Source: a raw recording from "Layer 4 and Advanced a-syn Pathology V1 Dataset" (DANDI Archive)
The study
Alpha-synuclein preformed fibrils, which seed Lewy-like aggregates, were injected into mouse primary visual cortex (V1), and neuronal calcium was imaged there in living mice months later. This mouse belongs to the advanced-stage group (Thy1-jRGECO1a). The file does not say whether it received fibrils or was a control.

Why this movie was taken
It is a visual stimulation run (labelled DG, read as drifting gratings) 13 months after injection. Stimulus times are not stored. Two-photon imaging of jRGECO1a, a red calcium indicator in excitatory neurons that brightens when they fire; it does not label aggregates. Left: fluorescence, fixed contrast. Right: same field, dF/F above each pixel's 30th percentile in this clip, black 0% to white +17%; fine speckle is noise, embossed edges are tissue motion. Raw rate 10 Hz, 4 frames averaged per movie frame (0.4 s); 150 frames, 0 to 59.6 s, an excerpt (raw frames 852-1451 of 1500). Rigidly aligned, smoothed in time and space; bleaching not corrected. Scale not recorded; picture may be rotated or mirrored.

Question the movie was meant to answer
Does neuronal calcium signal in this V1 field change during the visual stimulation run, and if so where, when and in how many cells?

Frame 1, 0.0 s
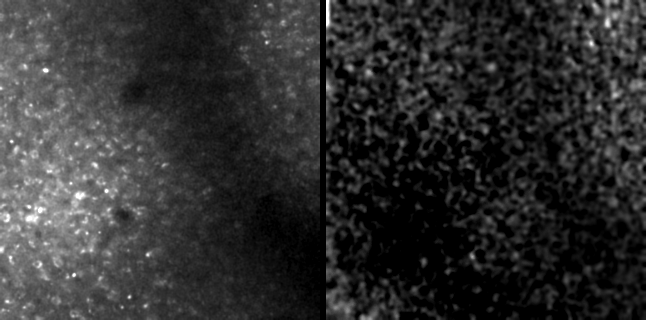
Excitatory neurons of mouse primary visual cortex fill this field, each reporting its own firing through jRGECO1a: spikes open voltage-gated calcium channels, calcium binds the indicator, and the cell brightens within tens of milliseconds, then fades over several hundred. In healthy V1, many of these cells fire to gratings of a preferred orientation or direction, while local inhibition keeps responses sparse. Seeded alpha-synuclein aggregates could disturb that balance by impairing synapses or altering excitability, so the run asks whether cells still respond 13 months after injection. This animal's treatment is unknown.

The labelled cells are densest on one side of the field, where several appear as small rings, as expected when indicator fills cytoplasm and spares the nucleus. Compact bright spots may be small somata or, as known for jRGECO1a, indicator stored in lysosomes; they are not evidence of aggregates. The broad dark band is probably the shadow of an overlying vessel, and the small dark spots are probably vessels too.

At this moment the population looks quiet. The cell-rich region sits near or below its baseline, with no convincing cell-sized transient. Weak elevation elsewhere, mainly toward the opposite upper edge, is diffuse and grainy, so it could be neuropil, slow drift or noise.

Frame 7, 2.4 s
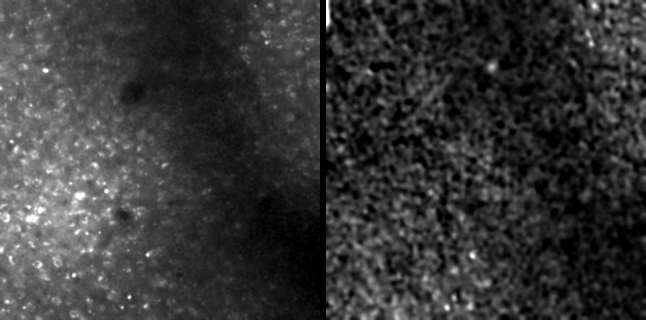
The excitatory network in the cell-rich region moves from a low point to a weak, shared rise in calcium. jRGECO1a stays below baseline there until about 0.8 s, climbs between 1.2 and 2.0 s, then roughly levels off a few percent up. The rise is broad rather than confined to cell bodies, so it probably comes mostly from neuropil, where many axons and dendrites sum their activity, plus out-of-focus cells. A grating response or an arousal change could drive this, but without stimulus times neither can be assigned. Tissue movement or blood-volume change could also contribute, since the vessel-shadowed side does not rise with it.

A few cell-sized spots stand out against this background. One in the lower cell-rich region brightens from 1.6 s, and one within the shadow band strengthens by 2.0 s; several weaker ones appear near the lower edge. These are probably single active neurons. The first two were already faintly visible at 0.0 s, so they are not necessarily newly recruited. Most individually visible somata show no distinct transient.

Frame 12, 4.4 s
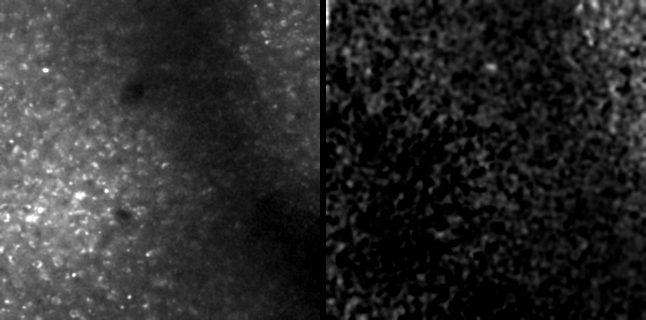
The shared calcium signal in the cell-rich region peaks and then collapses. It rises further to about 3.2 s, reaching some 5 to 6% above baseline and nearly 9% along the lower edge, weakens by 3.6 s, and is mostly at or below baseline by 4.4 s. A fall over roughly a second would fit neuropil firing stopping while calcium is cleared and unbinds from jRGECO1a.

The opposite upper edge stays elevated as this region darkens, much as at 0.0 s, but it is not opposed: it and the shadow band rise slightly at the peak and slip back afterwards. A steady offset there is better explained by slow bleaching than by a different active population, while the shared part could be neuropil, depth movement or blood-volume change. Paired bright and dark cell edges around 3.2 to 4.0 s show that the tissue does move. The lower spot I called a probable active neuron turns into such a crescent, so that reading is weaker now. The spot in the shadow band does not follow the collapse: it dips at the peak, then holds about 20% above its surroundings through 4.4 s with a compact shape, making it the better single-cell candidate. No widespread somatic response appears.

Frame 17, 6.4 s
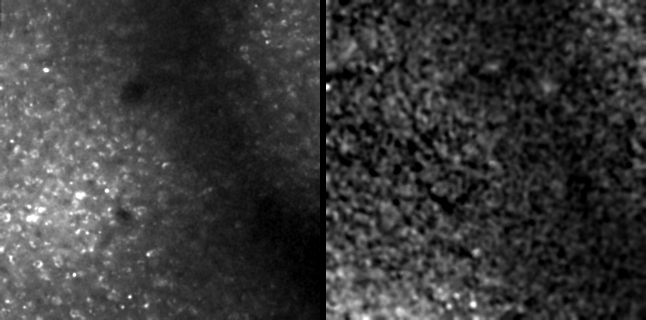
The excitatory network in the cell-rich region goes from a low back into a second shared rise. jRGECO1a stays low there until about 5.2 s, lifts first along the lower edge at 5.6 s, and by 6.4 s is elevated across most of the region, still strongest at that edge. This resembles the first rise, roughly 4 s earlier. Repeated gratings or arousal swings could drive recurrent neuropil activity, but two cycles without stimulus times cannot show locking.

The opposite upper corner stays almost constant as the cell-rich region brightens, so this rise is local rather than a change in illumination. The lower spot returns as a crescent, then a compact spot with a dark flank, so displacement may contribute there. The shadow-band source stays bright through about 5.2 s and then declines gradually while the surrounding network rises, so its time course is its own.

A second cell-sized source farther across the band switches on from 5.6 s and by 6.4 s stands about 16% above its surroundings, well beyond the fluctuations of comparable dim tissue. It is a probable single-neuron transient, although its baseline is dim. A few lower-edge spots also brighten by 6.4 s; most somata show no distinct transient.

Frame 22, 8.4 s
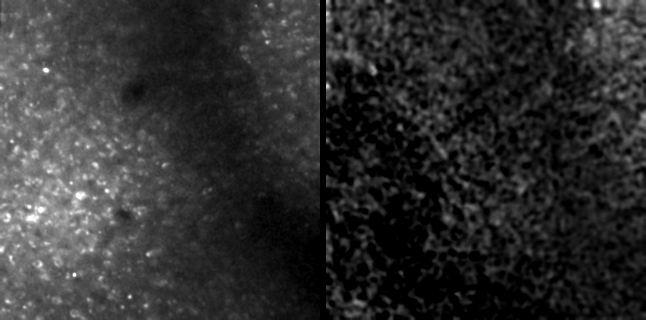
The second shared rise in the cell-rich excitatory population ends much as the first did. jRGECO1a peaks at about 6.8 s, dims from 7.2 s starting in the middle of the region, and is back to about baseline by 8.0 to 8.4 s; the lower edge, which reached nearly 10%, holds out until about 7.6 s. The two peaks are about 3.6 s apart. Falling neuropil activity would fit this decay. The opposite upper corner brightens slightly with the peak and then stays level, so it does not mirror the region.

Some tissue displacement is likely, because thin oblique lines, probably processes or vessel edges, emerge by 8.0 s. The dark rim beside the lower small vessel fades by about 7.2 s, but indicator-free tissue would look dark in dF/F whenever its surroundings rise, so that alone does not show movement. The new spot in the cell-rich side's upper part adjoins a constantly bright cell, so it may be a motion edge.

The shadow-band neighbour peaks at 6.8 s at about 18% above its surroundings, then weakens, flickers up again at 8.4 s and remains slightly raised. Its excess over nearby tissue makes a short burst in one neuron probable, even though it overlaps the shared rise. The lower-edge spots fade with the background. A compact spot at the opposite upper border strengthens from 7.6 s, but border motion could mimic it.

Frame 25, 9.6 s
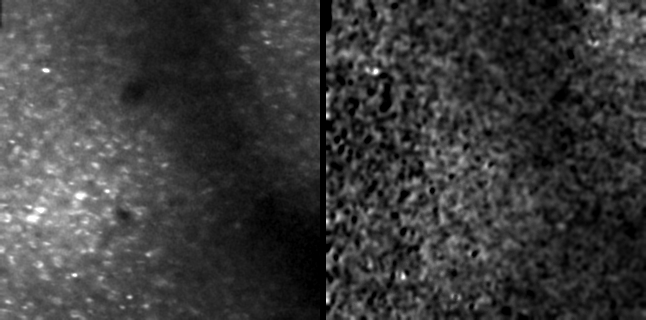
The cell-rich excitatory population leaves its low and begins a third shared rise, nearly 4 s after the previous one began. jRGECO1a recovers first beside the shadow band, from about 8.8 s, then across most of the region by 9.6 s. The earlier rise was strongest at the lower edge, so timing recurs better than spatial pattern. Renewed neuropil activity, from gratings or arousal, could contribute. The opposite upper corner stays raised and even brightens slightly, so the two sides are not alternating here.

Brain movement is now more directly visible: by 9.2 to 9.6 s many somata and bright puncta are smeared sideways in the fluorescence, probably by displacement within the averaged frames, with dark pits in dF/F. This could explain why the upper spot becomes a sideways doublet over a constantly bright cell, and why a lower spot strengthens from 8.8 s beside a similarly bright punctum. Neither is secure evidence of firing. The opposite upper-border spot fades by 9.6 s, and no widespread somatic response is distinguishable.

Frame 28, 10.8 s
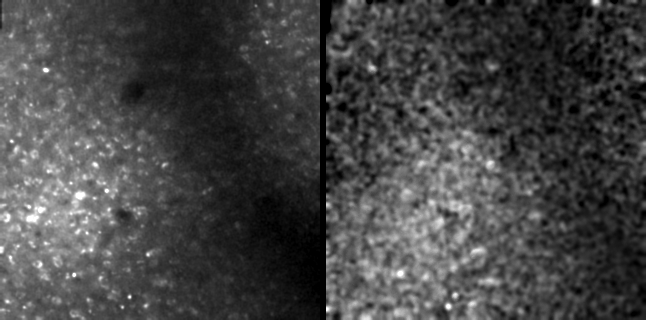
The cell-rich excitatory population carries its third shared rise further. jRGECO1a lifts across the middle and lower region by 10.0 s, strengthens by 10.4 s and is about 7% up and still climbing at 10.8 s; the upper part rises only about half as much. The opposite upper corner drops by two to three percent at 10.0 to 10.4 s, the first clear see-saw between the two sides. Somata regain sharp rings as the smear clears, yet the elevation persists, so within-frame blur alone does not explain it. Summed neuropil firing would fit, and so would a shift in depth. The lower small vessel now shows a dark patch in dF/F, which is what an indicator-free lumen would do while labelled tissue brightens around it.

Several compact spots emerge or persist. One beside the shadow band overlies a visible soma, going from a dark-flanked edge at 10.4 s to a round spot, and is a reasonable single-neuron candidate. The shadow-band source that was bright earlier is strengthening again at the same place, to about 15% above its surroundings. The persistent lower spot and at least one lower-edge spot sit on constantly bright puncta, where better focus could mimic firing. Most somata still show no distinct transient.

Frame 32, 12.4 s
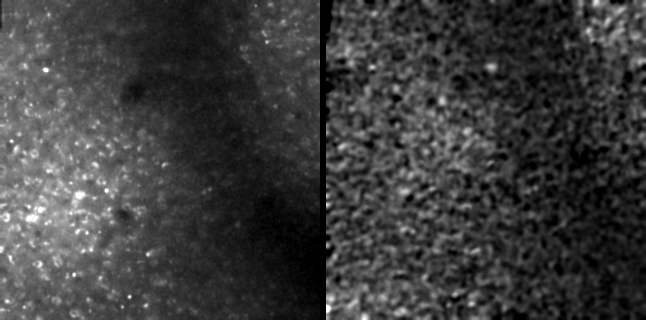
The third shared rise in the cell-rich excitatory population peaks and starts to collapse. jRGECO1a climbs to nearly 9% above baseline at about 11.6 s, spreading into the upper part, and this is the strongest rise so far. It weakens at 12.0 s and is about half its peak by 12.4 s. Peak spacing is now nearer 4.8 s, so the rhythm is only loosely regular.

Summed neuropil firing followed by calcium clearance could fit. The opposite upper corner recovers from about 11.2 s and keeps rising as the region falls, so its time course differs, but it does not simply mirror the population. The lower small vessel's dark core in dF/F persists to 12.0 s and goes with the elevation, as expected if labelled tissue brightens around a lumen without indicator. Embossed edges spread by 12.4 s, so some movement accompanies the fall.

The soma beside the shadow band stays round through 11.6 s, then fades with the background, so independent firing is unproven. A neighbour of the persistent lower spot brightens briefly, on the same schedule. The compact shadow-band source holds about 20% above its surroundings as the network collapses, at the same position as its bright episode of the first seconds. Repeated activity of one neuron is therefore probable, though no soma is clear there.

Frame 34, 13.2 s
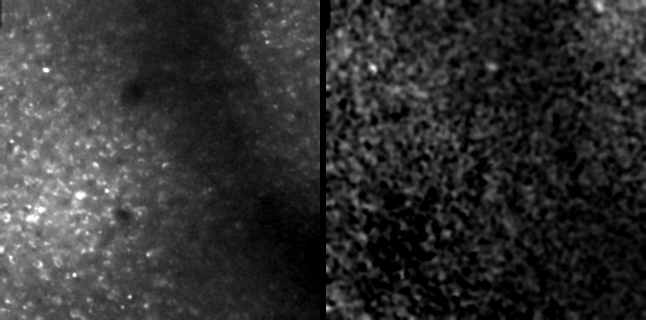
The cell-rich excitatory population continues to fall into its low: jRGECO1a is about half down at 12.4 s, drops further by 12.8 s and is only about 1% above baseline at 13.2 s, lowest where labelled somata are densest. Calcium clearance after neuropil firing stops could produce a decline over about 1 to 1.5 s. The drop at 12.8 s comes with paired bright and dark edges on many cells, so tissue is moving. By 13.2 s those edges have mostly gone while the low deepens, so sideways displacement alone is not enough; a depth shift or lower activity remains possible.

The upper part of this region and the opposite upper corner stay raised but slip down too, so the fall is shared and simply weaker there. The shadow-band source holds at about 20% above its surroundings through 12.8 s and weakens only slightly by 13.2 s, still a plausible single neuron. The upper cell-side spot returns at 12.8 s over the constantly bright cell, so firing and better focus cannot be separated. No widespread somatic response appears.

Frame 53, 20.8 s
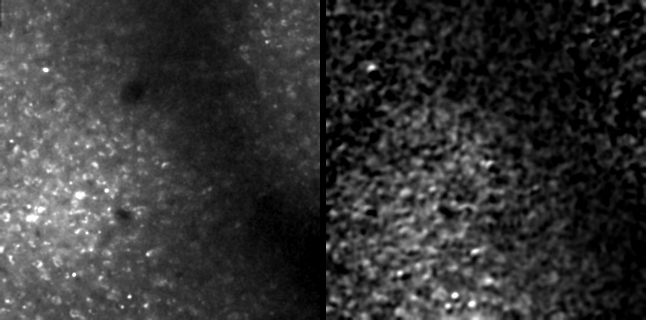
The cell-rich excitatory population passes through a fourth shared rise, its deepest low so far, and the build-up of a fifth rise. jRGECO1a is lowest at about 14.0 s, peaks at about 15.2 s and most strongly along the lower edge, falls well below baseline by 16.4 to 16.8 s, then recovers in small steps, with a partial rise at 19.2 s, a slight dip at 20.0 s and a clear elevation by 20.8 s. Summed neuropil firing and calcium clearance fit, but tissue also moves: many cells show oblique edges at 15.6 s and near-horizontal ones at 19.6 s. The rhythm stays loose.

The opposite upper corner is raised with the cell-rich region at 15.2 and 19.2 s and low with it at 16.4 s, so the two sides mostly move together. Only after 20 s does the corner fall while the region climbs.

Lower-edge puncta brighten with both rises and vanish in the deep low, so refocusing or shared input could drive them. The upper cell's signal persists through that low, arguing for partly independent behaviour, though not proving firing. The shadow-band source strengthens again at about 15 s, then fades slowly over several seconds, still faintly above its surroundings at 16.8 to 18 s. That gradual decline is unlike the faster collapses around it. No widespread somatic response appears.

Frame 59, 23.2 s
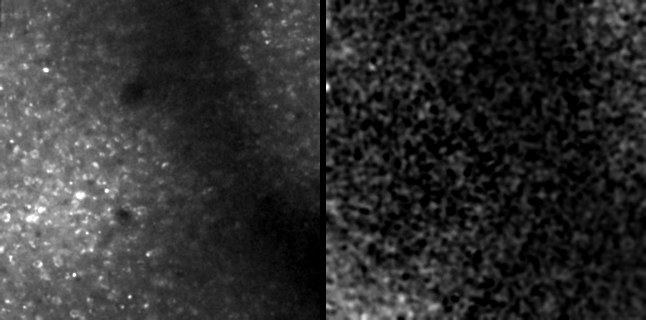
The cell-rich excitatory population peaks and then collapses in its fifth shared rise. jRGECO1a, already high at 20.8 s, climbs to a maximum of nearly 7% at about 21.6 s, weakens through 22.0 and 22.4 s, and is much lower by 22.8 s, except along the outer lower corner, which stays raised. Neuropil firing followed by calcium clearance could produce this roughly 1 s decline.

Plane movement also remains possible. Edges turn oblique at 22.0 to 22.4 s, and the opposite upper corner, darkest at the peak, recovers as the region falls, a clear see-saw in this cycle. The lower small vessel's dark core is weaker evidence: the lumen itself stays nearly constant while labelled tissue around it brightens and fades, as it should if it holds no indicator. By 23.2 s most embossing has gone, as if tissue had returned near its usual position.

The soma beside the shadow band, the lower spot and the lower-edge puncta brighten and fade on this shared schedule, so independent firing is not shown. The upper cell's spot also fades by 22.8 s, weakening my case for its partial independence.

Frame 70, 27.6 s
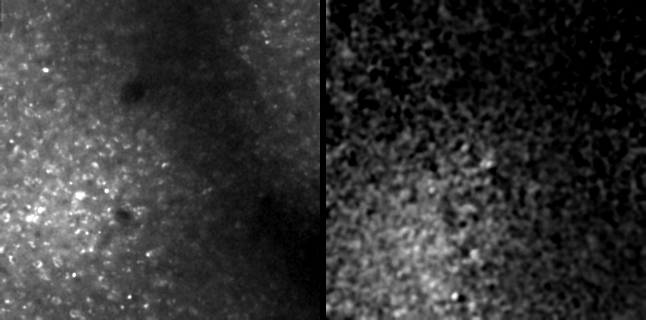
The excitatory population in the cell-rich region sinks into its longest low so far, then starts a sixth shared rise. jRGECO1a falls by 24.0 s, is lowest around 25.6 to 26.0 s, begins recovering across the lower and middle region by 26.8 s and is clearly raised there at 27.6 s. At least 6 s now separate this rise from the peak at 21.6 s, so the rhythm loosens further. A lull in neuropil firing followed by renewed input could explain this, but the opposite upper corner stays mildly raised through much of the low and darkens with the rise, keeping plane movement or blood volume in play.

The upper cell's signal returns at 24.8 to 25.6 s, during the low, then disappears. That again separates it from the shared rises, though refocusing of this constantly bright cell could do the same. The soma beside the shadow band and the lower spots reappear with the rise, some with dark flanks, so displacement remains likely. No widespread somatic response appears.

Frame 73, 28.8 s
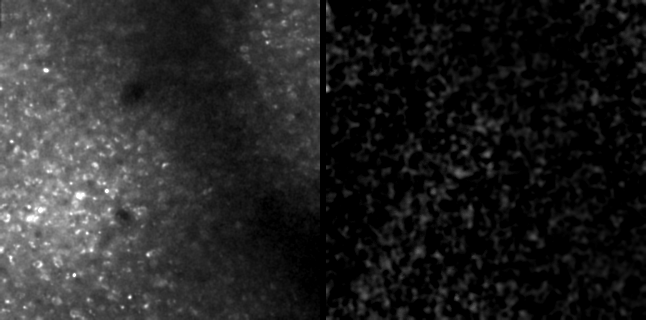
The sixth shared rise in the cell-rich excitatory population peaks at about 28.0 s, some 6.4 s after the fifth, and collapses by 28.8 s. jRGECO1a first spreads toward the shadow band, then fades from the outer side by 28.4 s, leaving an oblique strip of elevation beside the band before nearly the whole region drops to baseline or below. A rise of about 5.6% is lost in 0.8 s, more than half of it in the last 0.4 s. That speed is compatible with neuropil firing that stops: after gratings, jRGECO1a half-decay averaged 110 to 180 ms in Thy1 lines (PMC6181368) and 390 ms after viral expression (PMC4846379). A plane shift or blood-volume change is possible too, but the speed does not require it. The opposite upper corner stays dark through 28.4 s and recovers only slightly at 28.8 s, a weak see-saw.

The soma beside the shadow band and the lower spots remain visible to 28.4 s, then fade with their surroundings, so independent firing is still unproven. Few embossed edges remain at 28.8 s, suggesting little sideways displacement then. No widespread somatic response appears.

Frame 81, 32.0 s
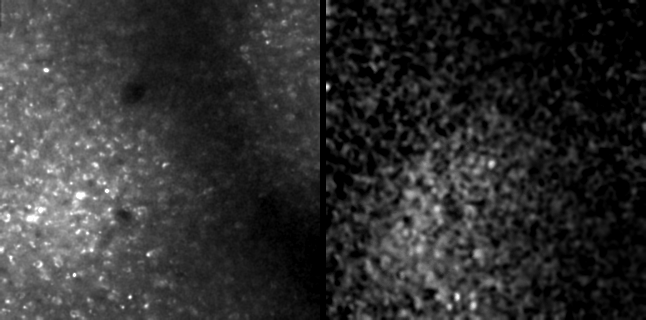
The cell-rich excitatory population sinks into another deep low and then builds a seventh shared rise. jRGECO1a is well below baseline by 29.2 s and still low at 30.0 to 30.4 s. It returns toward baseline by 30.8 s, then climbs clearly by 31.6 s and further by 32.0 s, at least 4 s after the sixth peak. Renewed neuropil firing would fit this roughly 1.5 s build-up.

Short oblique streaks across many cells at 30.0 to 30.4 s show the tissue displaced during the low. They are largely gone by 30.8 s, before most of the rise, so sideways movement alone does not explain it. The opposite upper corner is raised with the streaks and dark by 32.0 s, so the see-saw, and with it a depth shift or blood-volume change, remains a strong alternative.

The soma beside the shadow band brightens as a compact spot, joined by lower-edge puncta and a few small spots among the dense somata. They follow the shared schedule again, so refocusing and firing cannot be separated; most somata show no distinct transient.

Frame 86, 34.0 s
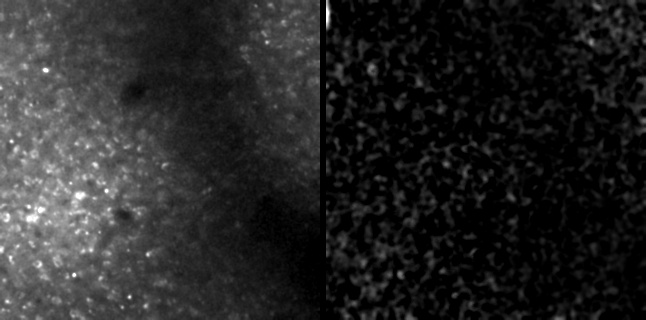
The cell-rich excitatory population peaks in its seventh shared rise and then collapses. jRGECO1a is strongest at about 32.8 to 33.2 s, roughly 5 s after the sixth peak, fades at 33.6 s from the shadow-band side, and reaches baseline or below by 34.0 s. Neuropil firing followed by calcium clearance could produce this fall of about 0.8 s. The lower small vessel's dark core and trailing process are clear in dF/F at the peak and vanish with it, but the lumen itself hardly changes, so they show labelled tissue brightening around indicator-free vessel rather than a plane shift. The opposite upper corner brightens from 33.6 s, so a depth or blood-volume contribution is still possible.

The soma beside the shadow band, a spot among the dense somata and two lower-edge puncta all fade by about 33.6 s, on the shared schedule. One lower spot does the opposite, standing out most at 33.6 s and lingering faintly, but it overlies a constantly bright punctum. The upper cell's faint ring returns at 34.0 s, again as the region falls. That recurring opposite phase makes refocusing by tissue movement a stronger explanation than independent firing.

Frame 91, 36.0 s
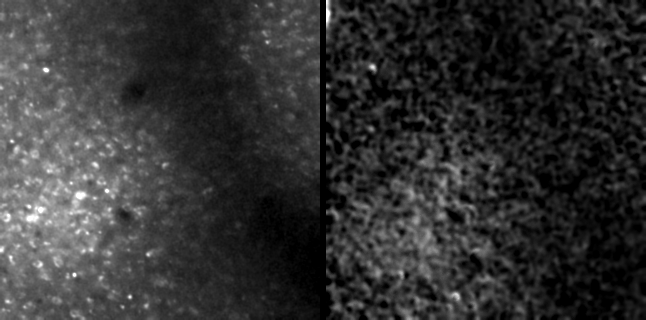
The excitatory population in the cell-rich region reaches the bottom of its low and then begins an eighth shared rise. jRGECO1a there is darkest at 34.4 to 34.8 s, recovers toward baseline by 35.2 s, lifts broadly by 35.6 s and is clearly raised through the middle and lower region at 36.0 s, about 4 s after the seventh rise began. The smooth build-up over roughly 1 s, not confined to somata, would fit renewed neuropil firing. The opposite upper corner brightens slightly as the low ends and stays raised while the region climbs, so the two sides are not opposed this time. Depth movement or blood-volume change is still not excluded. Curved edges at 36.0 s show some displacement; the dark flank on the lower small vessel could simply be unlabelled tissue beside a rising signal.

The upper cell's spot is strong at 34.4 to 34.8 s, nearly lost by 35.6 s, then returns during the rise, so my opposite-phase description was too strict. Its slightly shifted position on a constantly bright cell favours an edge effect. A lower-edge spot also overlies a bright punctum; no widespread somatic response appears.

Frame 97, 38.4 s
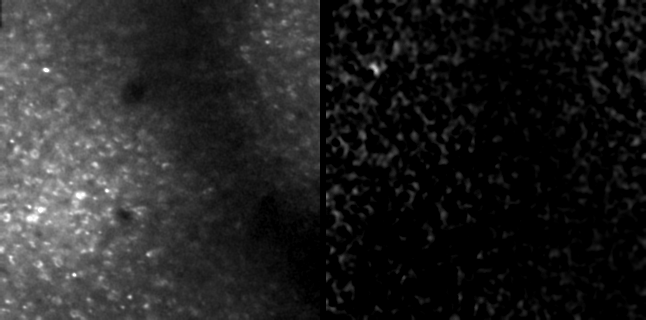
The excitatory population in the cell-rich region peaks in its eighth shared rise and then collapses into a deep low. jRGECO1a is highest at about 36.4 to 36.8 s, roughly 3.6 s after the seventh peak, halves by 37.2 s from the shadow-band side, and is mostly below baseline by 38.4 s. Calcium clearance after neuropil firing stops would fit this decline of about 1.5 s. However, somata smear obliquely at 37.6 to 38.0 s, so tissue is moving as the signal falls.

The opposite upper corner is raised at 37.6 to 38.0 s, then drops too. By 38.4 s nearly the whole field is low, which a simple see-saw does not explain and which points to a depth shift or blood-volume change. A patch that outlasts the rise covers the lower small vessel, so it probably reflects vessel displacement.

A lower spot on a bright punctum and the upper cell's spot both become doublets at 37.6 s, favouring motion edges over firing. No widespread somatic response appears.

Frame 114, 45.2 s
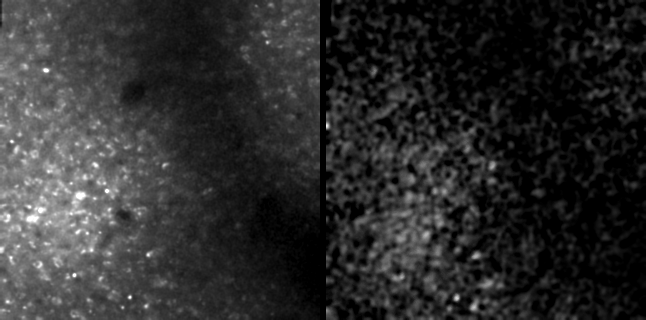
The excitatory population in the cell-rich region completes a weak ninth shared rise, sinks into a low and enters a tenth. jRGECO1a returns first along the lower edge at 39.6 s, then by 40.8 s forms an oblique strip beside the shadow band, about 4 s after the eighth peak and only 1 to 2% above baseline. The strip is gone by 41.6 s and the low is deepest at 42.0 s. Recovery starts beside the band at about 43.2 s, stalls briefly at 44.0 s and is broad by 45.2 s. Neuropil firing and calcium clearance still fit, but near-horizontal edges at 39.6 s and fresh edges at 44.0 s show tissue displacement.

The lower spot, on a bright punctum, looks prominent in dF/F at 39.6, 44.0 and 45.2 s and dim at 40.8 s. Its excess over nearby tissue is nevertheless about as large at 40.8 s as at 39.6 s, and vanishes in the deep low at 42 s, so it still partly follows the shared signal. Local refocusing and shared firing cannot be separated. The soma beside the band reappears by 44.0 s. The opposite upper corner is mildly raised at 45.2 s, not opposed to the region. No widespread somatic response appears.

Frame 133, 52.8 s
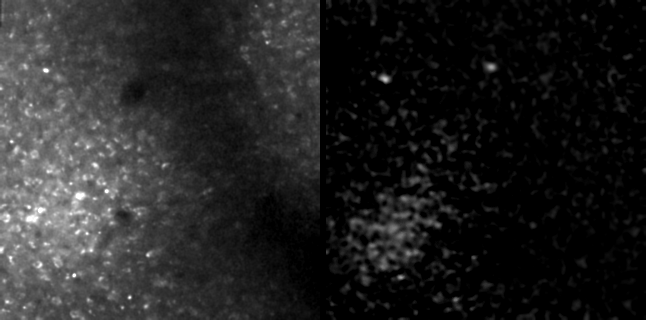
Two cell-sized sources near the upper part of the field now show the clearest single-neuron activity so far. The first, faint at 48.8 s, already exceeds the dF/F display range by 49.2 s and peaks at 50.4 to 50.8 s, when its raw fluorescence is roughly 90% above its resting level. It sits on a dim resting soma beside the constantly bright cell, which changes by only a few percent. It is still bright at 51.6 s and much weaker by 52.8 s. The climb of about 2 s points to a train of spikes rather than one, and displacement would have moved the neighbour too.

The second, in the shadow band, rises from about 50.8 s, is clear at 51.2 to 51.6 s and persists at 52.8 s. It occupies the same place as the source that was bright in the first 6 s and again at about 11 to 15 s, and was silent from roughly 24 s, so the same neuron has probably become active again. It still lacks a clear resting soma.

The cell-rich population holds its tenth rise to about 47.6 s, drops by 48.8 s, and makes an eleventh that peaks around 51.2 s. By 52.8 s only a patch over the densest somata stays raised. Both spots remain visible through that collapse, so they are at least partly independent of the shared signal. Whether a grating drove them is unknown. Refocusing of the constantly bright cell does not explain this transient.

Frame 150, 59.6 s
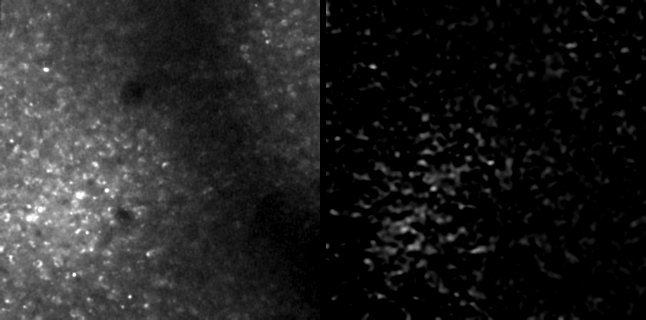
The neuron-like source in the shadow band stays active to near the end, about 7 to 8 s from its onset: it brightens further to a peak at about 54.4 s, stays strong through 56.0 s, weakens at 57.2 s and is nearly gone by 58.4 s. jRGECO1a normally fades within a second or so of spiking, so sustained or repeated firing is probable. It holds its place while the surrounding tissue falls to a deep low at 54.0 s, and this is its third bright period at one site, which makes a single neuron much more likely than displaced tissue, although its dim baseline inflates dF/F. The upper cell's neighbour fades by 55.2 s, consistent with a shorter burst.

The cell-rich population stays low through 56.0 s, recovers patchily at 57.2 s and makes a weak twelfth shared rise that reaches only about baseline at 58.8 s. Horizontal streaks at 59.6 s show tissue movement, so neuropil firing and displacement remain inseparable. A lower spot on a bright punctum reappears between 55.2 and 58.4 s, partly out of step with that rise, and another near the outer lower edge flashes for about a second at 54.4 s; both are too weak to assign to firing.

Across the clip, these two sources, and probably a brief third one across the shadow band at 5.6 to 8.8 s, show convincing single-cell activity; none can be linked to gratings or to pathology.

